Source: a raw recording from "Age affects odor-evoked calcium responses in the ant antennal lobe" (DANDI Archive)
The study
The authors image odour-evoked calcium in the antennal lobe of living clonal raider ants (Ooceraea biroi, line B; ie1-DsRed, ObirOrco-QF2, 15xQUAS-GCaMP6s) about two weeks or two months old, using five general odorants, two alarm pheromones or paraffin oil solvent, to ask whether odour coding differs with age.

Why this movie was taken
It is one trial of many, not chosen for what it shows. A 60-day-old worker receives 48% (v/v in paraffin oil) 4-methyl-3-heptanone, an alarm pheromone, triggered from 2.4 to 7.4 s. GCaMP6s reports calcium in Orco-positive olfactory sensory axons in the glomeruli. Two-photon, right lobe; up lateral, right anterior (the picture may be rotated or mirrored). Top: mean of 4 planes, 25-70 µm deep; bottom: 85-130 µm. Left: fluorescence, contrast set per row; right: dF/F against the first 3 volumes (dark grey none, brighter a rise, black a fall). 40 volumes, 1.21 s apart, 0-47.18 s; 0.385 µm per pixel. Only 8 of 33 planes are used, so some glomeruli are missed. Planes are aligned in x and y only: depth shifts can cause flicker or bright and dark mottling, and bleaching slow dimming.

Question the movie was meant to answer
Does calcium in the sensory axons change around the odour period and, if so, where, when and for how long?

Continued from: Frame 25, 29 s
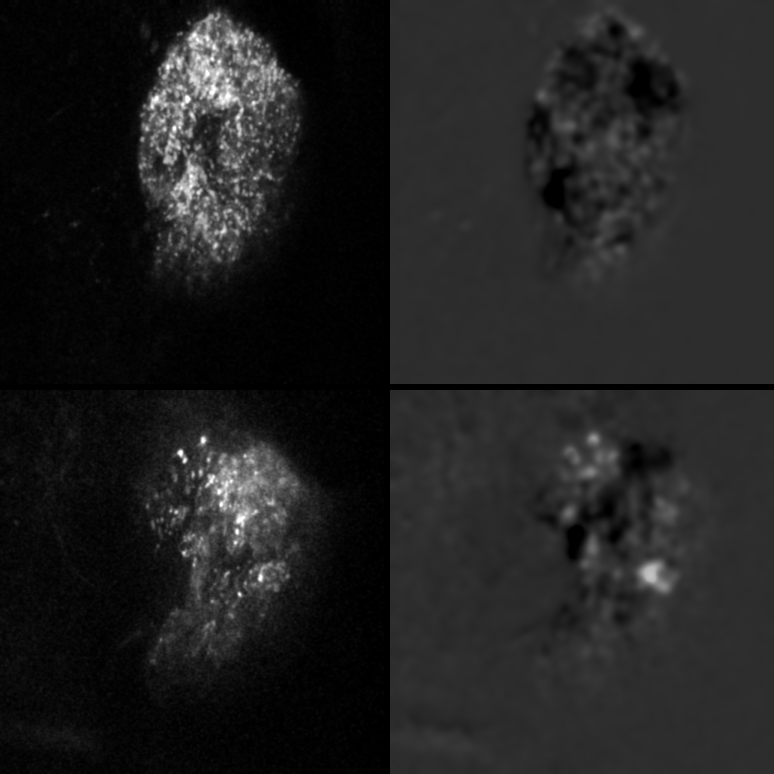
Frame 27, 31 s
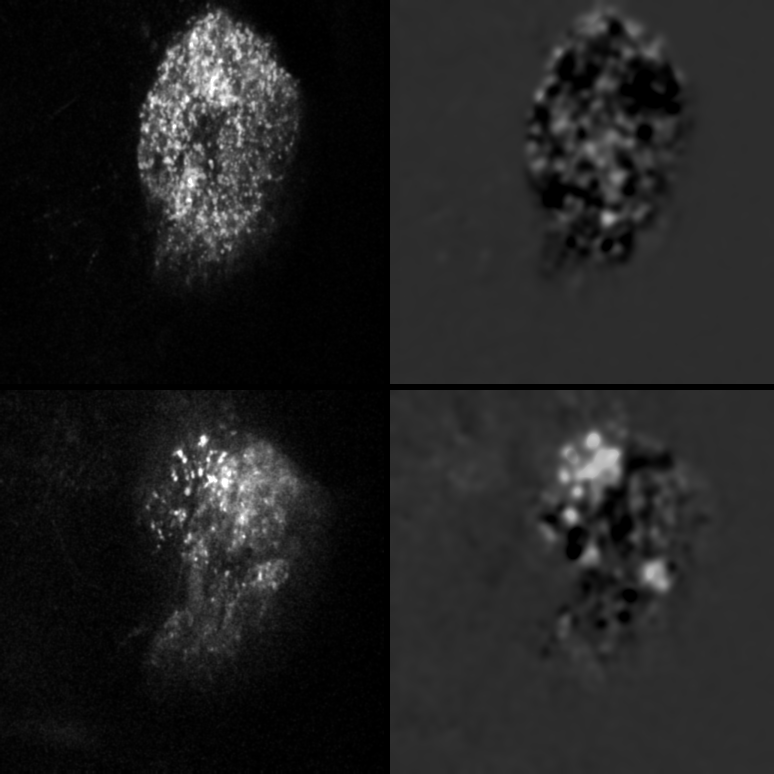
The responding glomerulus still holds its calcium about 24 s after the odour command ended, through another abrupt movement of the lobe. Its axons change little at 30 s. By 31 s the anterior notch has filled and the posterior core is less intense, giving a more even patch with a mean rise of about 50%. In that same volume the posterolateral puncta brighten and partly merge, dark spots return medial to the responder, and coarse mottling sweeps the shallow slab. One sudden change across both depths, with rises and falls interleaved, fits the brain shifting, perhaps through muscle contraction or haemolymph pulsation, better than odour input. The change in shape is therefore depth, but the level is not only depth: filled patches at 15 and 27 s carried nearly 80 and 60%, so the axons are slowly clearing calcium.

The rounded patch lateral to the responder weakens at 30 s and is down to about 7% in broken streaks at 31 s. A weak second input would now be nearly over, although the movement may also have hidden it. The anterolateral fall persists through quiet and moving volumes at about 20%, against some 4-5% for the rest of the shallow slab. Mottling blurs its outline, but movement does not create it.

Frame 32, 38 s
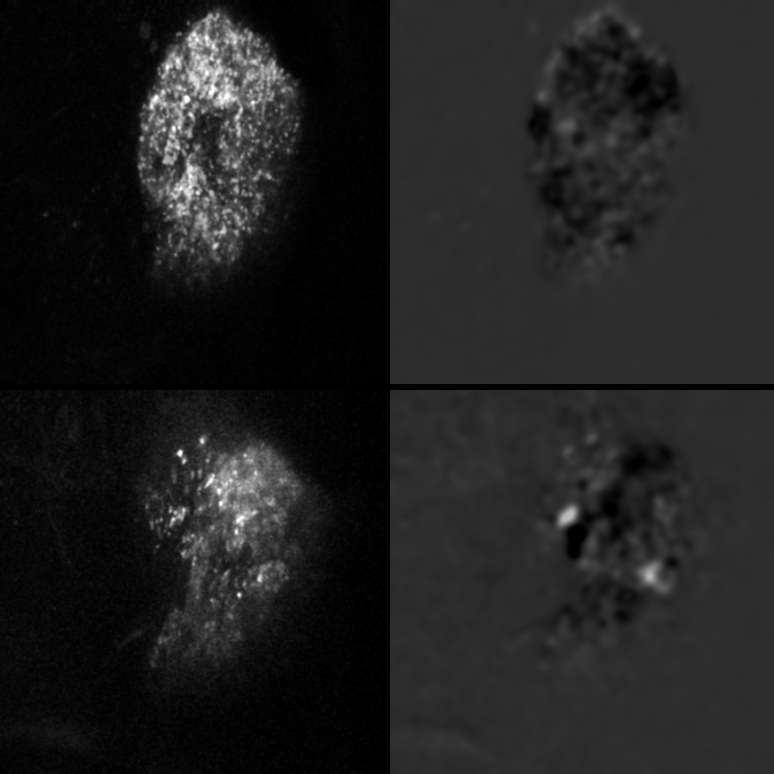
The responding glomerulus has lost about half of its peak calcium by 30 s after the odour command ended. From 31 to 36 s its axons show a broad rise that declines steadily from about 50 to 40%, while the posterolateral puncta stay bright and the same mottling only strengthens and weakens. At 38 s most displacement signs collapse together, and the glomerulus narrows to a bright posterior core with dimmer arms around a notch, averaging 35%. The sudden narrowing is mostly depth, but at 13 s, with the puncta similarly faint, the same territory averaged over 70%. Slow recovery is therefore real, while the surviving core suggests some lingering pheromone or continued firing.

The lobe held its shifted position for about 5 s, which fits a sustained muscle contraction or posture better than a haemolymph pulse. It has not returned exactly: a bright posterior punctum paired with a dark patch remains, as expected of a displaced structure.

As the mottling clears, the anterolateral fall remains, at about 16% in the shallow slab. The rest of that slab looks diffusely darker by some 5%, which fits bleaching, so bleaching accounts for only part of the local fall. The faint patch lateral to the responder reappears weakly, at under 10%, too small now to interpret.

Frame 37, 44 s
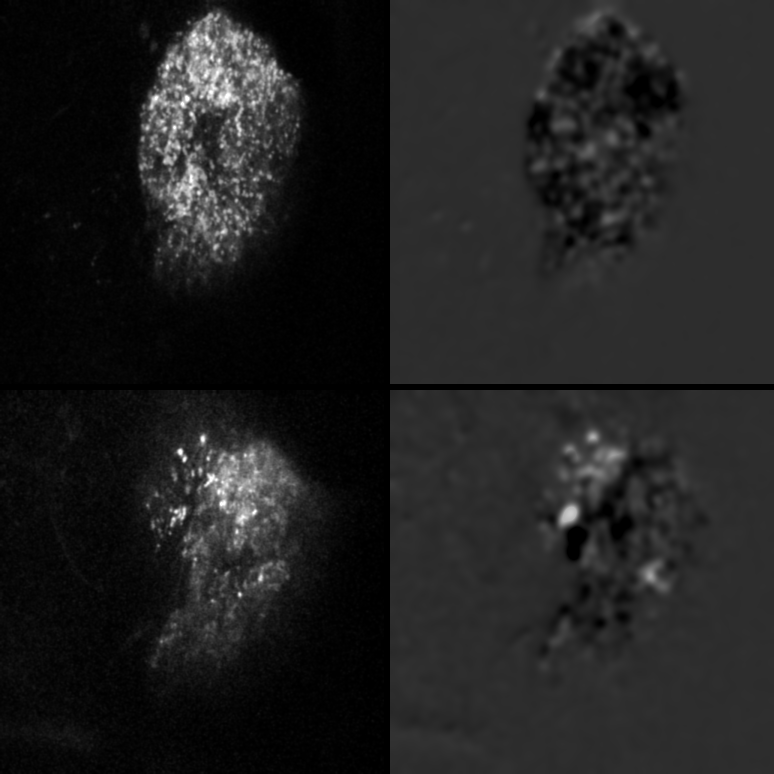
The responding glomerulus continues to clear its calcium, about 36 s after the odour command ended, though it remains above baseline. Its axons hold a bright core with a notch through 40 s, then the core dims and narrows. By 44 s only a weaker crescent is left, the mean rise is a little under 30%, and the oval stands out less in raw fluorescence.

The lobe is moving again: the posterolateral puncta brighten stepwise, ease at 42 s and return at 44 s, while mottling sharpens in the shallow slab. Earlier, strongly brightened puncta accompanied a broader, filled glomerulus; the smaller movement now leaves it notched. At 24 and 30 s, with the puncta at about this brightness, the mean rise was still over 50%, so the loss is recovery rather than depth alone, perhaps as lingering pheromone wanes or the receptor neurons adapt.

Little remains lateral to the responder, so any weak second input is over. The anterolateral fall thins in the deep slab but persists in the shallow one at about 18%, against 6% for the rest of that slab. Bleaching can supply the general dimming, but the extra local loss still fits inhibition.

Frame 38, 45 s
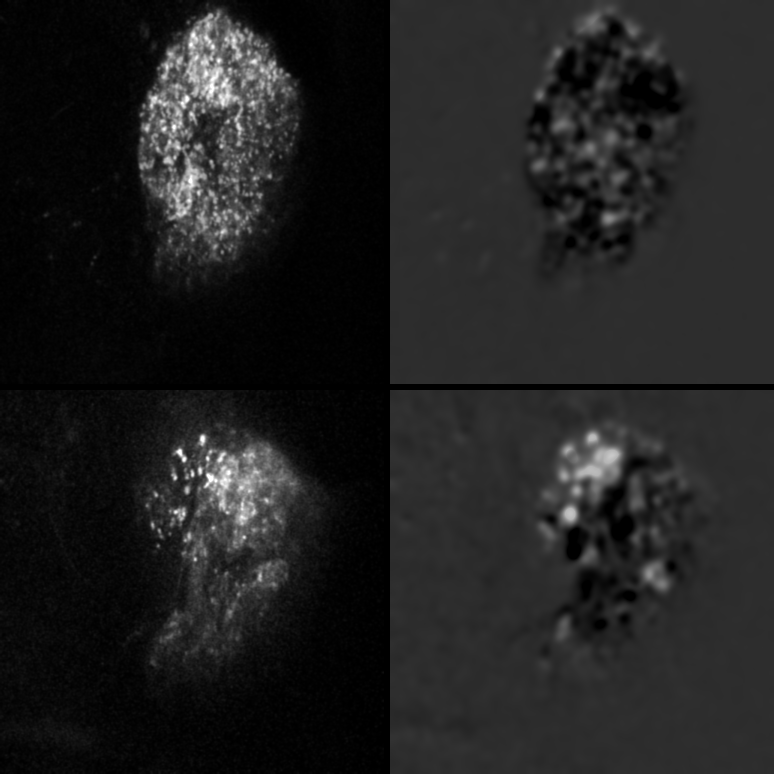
The responding glomerulus still holds calcium about 37 s after the odour command ended, and its slow recovery continues beneath a change of shape. The crescent has filled into a broader, more even patch without a sharp core, and its oval stands out again in raw fluorescence, but its mean rise, a little under 30%, is the same as at 44 s. The posterolateral puncta brighten and merge in the same volume while dark spots medial to the responder deepen, so the earlier pairing of bright puncta with a filled glomerulus has returned and the refilling is probably depth, not renewed firing. In a matching position at 33 s the mean rise was close to 50%, so the axons have lost much of their remaining calcium since then, without yet reaching baseline.

An elongated rise lateral to the responder strengthens beside a dark band, away from the earlier rounded patch; this pairing fits displacement better than second input. The shallow anterolateral fall persists at about 20% amid coarser mottling. It is still deeper than the general dimming, so inhibition remains the likelier cause of the excess.

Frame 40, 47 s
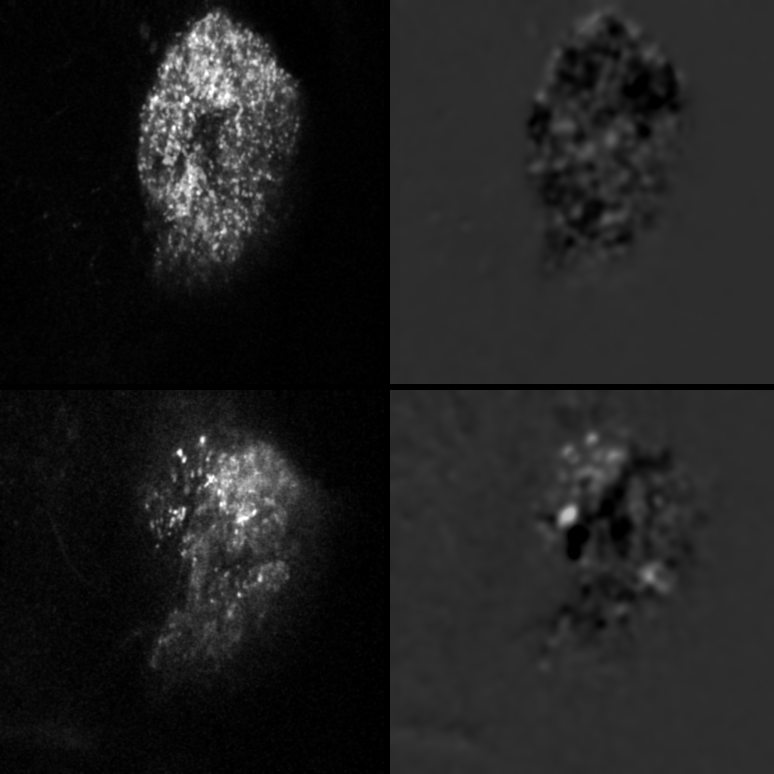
The responding glomerulus ends the recording with calcium still above baseline, about 40 s after the odour command ended. At 46 s its axons keep the filled patch while the posterolateral puncta brighten further. By 47 s most puncta fade and the shallow mottling eases, so the lobe has moved partway back toward its baseline position. The glomerulus narrows with it to a small posterior core and a dim crescent.

Its mean rise is now just over 20%, roughly a quarter of the peak near 15 s. At 18 s, with the puncta equally dim, it was about 65%, so recovery is genuine but slow, from waning pheromone or adapting neurons. The general dimming of the shallow slab, about 6%, is too small for bleaching to explain much of it. One bright punctum beside a dark patch shows that realignment is incomplete.

Only a faint streak remains lateral to the responder, where a weaker rise had lasted from 6 s to about 30 s. The anterolateral fall persists in the shallow slab at about 17% and darkens again in the deep one. This trial therefore shows one strong, slowly recovering glomerular input, probably a weak second one, and a local, long-lasting fall that most likely reflects inhibited axons.

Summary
Orco-positive olfactory neurons carry odour information from the antenna to glomeruli of the antennal lobe. In insects generally, axons sharing a receptor converge on one glomerulus, and their spikes admit calcium at the terminals, which GCaMP6s reports here as input to the lobe. Before the odour these axons showed no organised change. A small anterior rise at 5 s, about 2.4 s after the trigger, was probably the onset of a response that filled one compact glomerulus, some 13 µm across, at the anterior edge of the deep slab by 6-7 s. Its calcium kept climbing after the command ended, peaked near 80% above baseline at about 15 s, then declined slowly to about half that by 36 s and just over 20% at 47 s. From 6 s a rounded anterolateral patch of the shallow slab lost fluorescence and stayed about 15-20% below baseline, probably because its axons were inhibited. A weaker rise lateral to the responder lasted from 6 s to about 30 s and may be a second input. The lobe also moved in depth, most abruptly at 31 s, reshaping these patches and making lateral puncta brighten and fade.

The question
Yes, with limits. Calcium rises in the sensory axons of one sampled glomerulus at the anterior edge of the deep slab. The 0 s frame lacks the rise; 10, 18 and 31 s show it in the same place; 47 s shows it weakened. It begins around 5-6 s, during the odour command, peaks about 7 s after the command ends at 7.4 s, and falls with a half-time of roughly 20 s; its end lies beyond the recording. A fall begins at 6-7 s in a separate anterolateral territory of the shallow slab and lasts to the end. A weak lateral rise of 20-30% is probable but not certain. Another recording of this ant with the same odour repeats the main rise, more weakly, and the fall in the same places. A recording of this ant with 4-methyl-3-heptanol shows no comparable rise at the main site and no distinct disc-shaped fall, so a mechanical effect of the air pulse is unlikely, though its planes may not match exactly. There is no solvent trial here, planes are missing, and age cannot be addressed.

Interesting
1. The input greatly outlasts the odour command and decays far more slowly than GCaMP6s should. Lingering pheromone or prolonged receptor firing could explain this; in flies, intense odour pulses leave olfactory neurons firing after the pulse (PMC4994068). A young ant given ethylpyrazine also shows rises lasting tens of seconds, so persistence need not be special to alarm pheromone. I am confident of the persistence and the slow decline, unsure of the cause. Measuring odour at the antenna with a photoionisation detector, alongside sensillum recordings and briefer pulses, would separate them.

2. The anterolateral fall is rounded, begins with the odour, deepens to about 20% while the rest of the shallow slab is still near baseline, and ignores reversals of the lobe's movement. Bleaching and drift therefore explain it poorly, and I am moderately confident that it is inhibition. Candidates are a receptor silenced by the odour, electrical inhibition between neurons sharing a sensillum, as in flies (PMC6451019), or GABA acting on the axon terminals (PMC6416470). Solvent trials, a calcium-insensitive reference marker with three-dimensional alignment, sensillum recordings and GABA receptor blockers would distinguish them.

3. The responder often forms a crescent around a dim core (18 s), then fills as the lobe moves (31 s). Axon terminals may be concentrated in an outer shell, as in honeybees (PMC4148592), or two glomeruli may adjoin. I am moderately confident that depth matters, less so about a shell. Full stacks with a structural label, or single-axon tracing, would test this.

